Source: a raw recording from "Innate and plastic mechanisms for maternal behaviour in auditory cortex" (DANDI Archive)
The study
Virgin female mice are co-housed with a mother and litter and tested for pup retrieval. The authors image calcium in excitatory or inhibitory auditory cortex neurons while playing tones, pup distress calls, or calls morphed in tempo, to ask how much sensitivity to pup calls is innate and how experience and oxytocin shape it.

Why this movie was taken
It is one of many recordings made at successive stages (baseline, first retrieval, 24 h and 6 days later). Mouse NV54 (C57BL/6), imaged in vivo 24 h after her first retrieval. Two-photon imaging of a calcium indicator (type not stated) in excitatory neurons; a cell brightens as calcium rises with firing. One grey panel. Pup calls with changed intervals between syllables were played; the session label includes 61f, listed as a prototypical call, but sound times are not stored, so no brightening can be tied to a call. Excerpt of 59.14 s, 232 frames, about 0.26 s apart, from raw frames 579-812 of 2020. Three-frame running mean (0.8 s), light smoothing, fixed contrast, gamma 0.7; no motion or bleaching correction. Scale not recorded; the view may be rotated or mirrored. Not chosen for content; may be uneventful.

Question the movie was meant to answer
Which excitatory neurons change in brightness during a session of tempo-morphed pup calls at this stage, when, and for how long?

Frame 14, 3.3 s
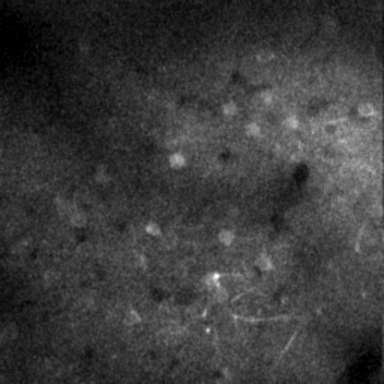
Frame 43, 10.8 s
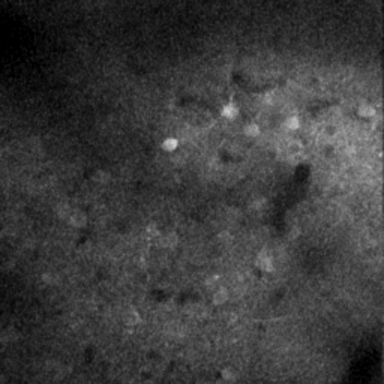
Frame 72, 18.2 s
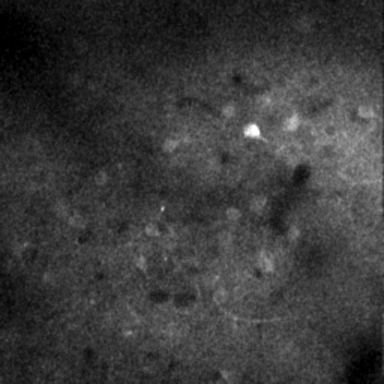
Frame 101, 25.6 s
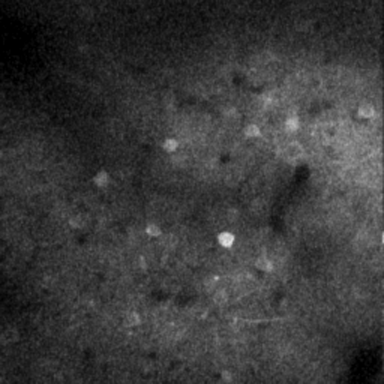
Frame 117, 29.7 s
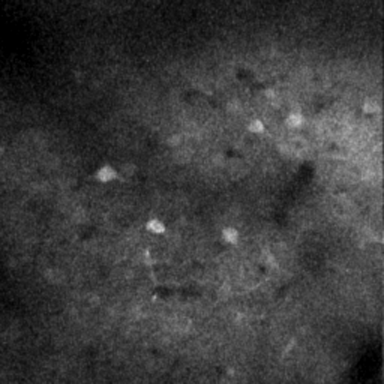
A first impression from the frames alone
A second, changing group is active about 5-7 s after each upper-cluster onset. Seen: near-synchronous rises in several cells occur at about 0.5 s (central, far-left), 11.5-12 s (perivascular, far-left, upper-right neurites), 22 s (central, triangular, right-edge), 32 s (far-left, during motion), 43 s (lower-left, central, triangular, right-hand branched process) and 52.4 s (triangular, central, right-edge, lower-left, perivascular). These six events are about 9-11 s apart and fall in the opposite part of the 40-frame cycle from the upper-cluster flares. The notes treat only the upper-cluster neuron as regular. Inference: a second sound in the cycle, a sound-offset or rebound response, or a network event after each trial could recruit a different subset each time. The timing looks looser than the upper-cluster neuron's, and the grouping is post hoc: other activity (about 15, 19.5 and 27 s) falls outside this window.

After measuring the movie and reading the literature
Changing cells brighten between one neuron's regular flares
In one mouse, a shifting mix of auditory cortex neurons brightened more often than chance about 5 to 7.5 seconds after a neuron that flares every 10 seconds, and again more weakly in a later session, but whether calls cause this is untested because sound times are missing.

What cannot be tested comes first. Sound times are not stored and only 232 of 2020 frames are supplied, so no delay from a call can be measured. The source paper could not be opened.

What is seen is this. One upper-cluster neuron flares strongly in 5 of 6 cycles about 10 s apart. In raw frame numbers it sits at phase 1-2 of a 40-frame cycle. Other ROIs in this mouse lock to the same phase six days later and at baseline, so the acquisition has a trial clock. That a call plays near phase 0 is inferred.

With that neuron removed, 33 of 73 onsets fall in phase 22-30, about twice the expected 17. Correcting for a free choice of window leaves p near 0.015. The window is favoured in 5 of 5 full cycles and no single cycle carries it. The cells differ each time: 3 to 10 ROIs join, and any two full cycles share at most three.

The first reader's list of six events is too generous. Only three, near 11.5, 43 and 52 s, bring four or more onsets within five frames. The others are one or two bright cells, or spread out, and the first is cut by the clip start. The fold test without a chosen window is marginal (0.026 and 0.092), and the still first half alone gives 0.078.

One of five other movies repeats it, weakly: the same mouse at six days, 29 of 77 onsets against 18 expected, p = 0.02-0.03 or 0.11 depending on the null. Her baseline movie shows no excess, 13 of 63, though the test had 87% power. The difference from baseline is clear at 24 h but not at six days, so no change with maternal experience is claimed. Three other mice show nothing, with too faint a clock to count.

Averaging cannot produce a 40-frame window, and shifting the same averaged traces removes it. A lucky excerpt could. Movement is not phase-locked, and the excess survives regression and removal of the worst epoch, yet the strictest low-motion frames show no difference.

The leading reading is late network or state-dependent activity, about 38%. Chance (30%) and an ordinary response to calls played at phase 20 (22%) remain close. The nearest paper opened reports post-stimulus firing of hundreds of milliseconds, sometimes over a second; the long delay and shifting membership would be new, if the clock is the sound. All fifty trials with sound times would decide.

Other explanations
1. Chance clustering of large spontaneous events in a short clip; about 30%. For: 3 of 6 strict bursts, fold test 0.026/0.092, first half 0.078, 6 d whole-raster 0.11, nothing in 4 of 5 other movies. Against: window-corrected 0.009-0.017, 5 of 5 cycles, same-animal repeat.

2. Calls play near phase 20 and this is the ordinary morph-specific response; about 22%. For: 2020 = 20 + 50x40 and 820 = 20 + 20x40 allow it, and varied calls would recruit varied cells. Against: the clock cells would then fire some 5 s late within about 3 frames, and baseline should show the window too (13 of 63).

3. Movement or arousal; about 6%. For: equal rates in strict low-motion frames; motion correlates weakly with rises at 6 d (0.26) and baseline (0.25). Against: motion is not phase-locked (p = 0.37 and 0.41), the excess survives regression (p = 0.002; 0.052 at 6 d) and removal of frames 112-145 (29 of 65, p < 0.001). Arousal without image motion is untested.

4. Two sounds per 40 frames; about 4%. For: 20-frame harmonic 6.3 against 1.0 at 40 frames in the main movie. Against: 1.2 at 6 d, and the clock cell skips alternate 20-frame steps.

Sound-offset response: sub-case; printed offset and post-stimulus responses last tens to hundreds of ms, sometimes just over 1 s.

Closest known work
Nearest: PMC7431571 (opened, passages), post-stimulatory firing in auditory cortex of passively listening marmosets. Same: activity after the sound with no task. Differs: hundreds of ms, in some cases over a second, single units. Left as new, if the sound is at phase 0: a 5-7.5 s delay and changing membership.

PMC13725235 (opened, passages): offset responses, mouse auditory cortex, two-photon; 500 ms sounds, read to 0.8 s after onset.

PMC13496207 (opened, passages): passive mice, stimulus-inhibited ramp-up cells late in the interval; visual and parietal cortex, 0.5-2.5 s intervals, present in naive mice.

PMC13326863 (opened, passages): sound-triggered and spontaneous whisking and auditory cortex; whisking latency about 0.1 s.

PMC13321355 (opened, passages): brain-wide pup-call responses after maternal experience; nothing on seconds-late activity in the passages read.

PMC8057817 and PMC13431271: abstracts only.

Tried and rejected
- "Six events": narrowed to 3 of 6 strict population bursts.
- "Gained after retrieval": dropped; interaction with baseline significant at 24 h, not at 6 d.
- A fixed second ensemble: rejected, overlaps 0-3 ROIs.
- One burst carrying the result: rejected in the main movie by leaving out each cycle; at 6 d p rises as high as 0.10.
- Detection threshold: main p <= 0.005 in 9 of 9 settings; 6 d below 0.05 in 6 of 9; baseline 0 of 9.
- Processing artefacts: the 3-frame mean and smoothing blur onsets by about a frame and cannot build a 40-frame window; shifting ROIs independently, with the same averaging, gives p < 0.001 (main) and 0.003 (6 d). No projection was made and no duplicate frames were found. Excerpting matters: 232 of 2020 frames hold about 5 cycles, so a lucky excerpt is possible. Bright pixels saturate (8,232 pixel values), which flattens peaks rather than onsets.
- Neurites counted as cells: ROIs correlated above 0.6 merged, but separate processes of one cell may remain.
- Not run: sound alignment, full recording, identity of second-group cells across days.

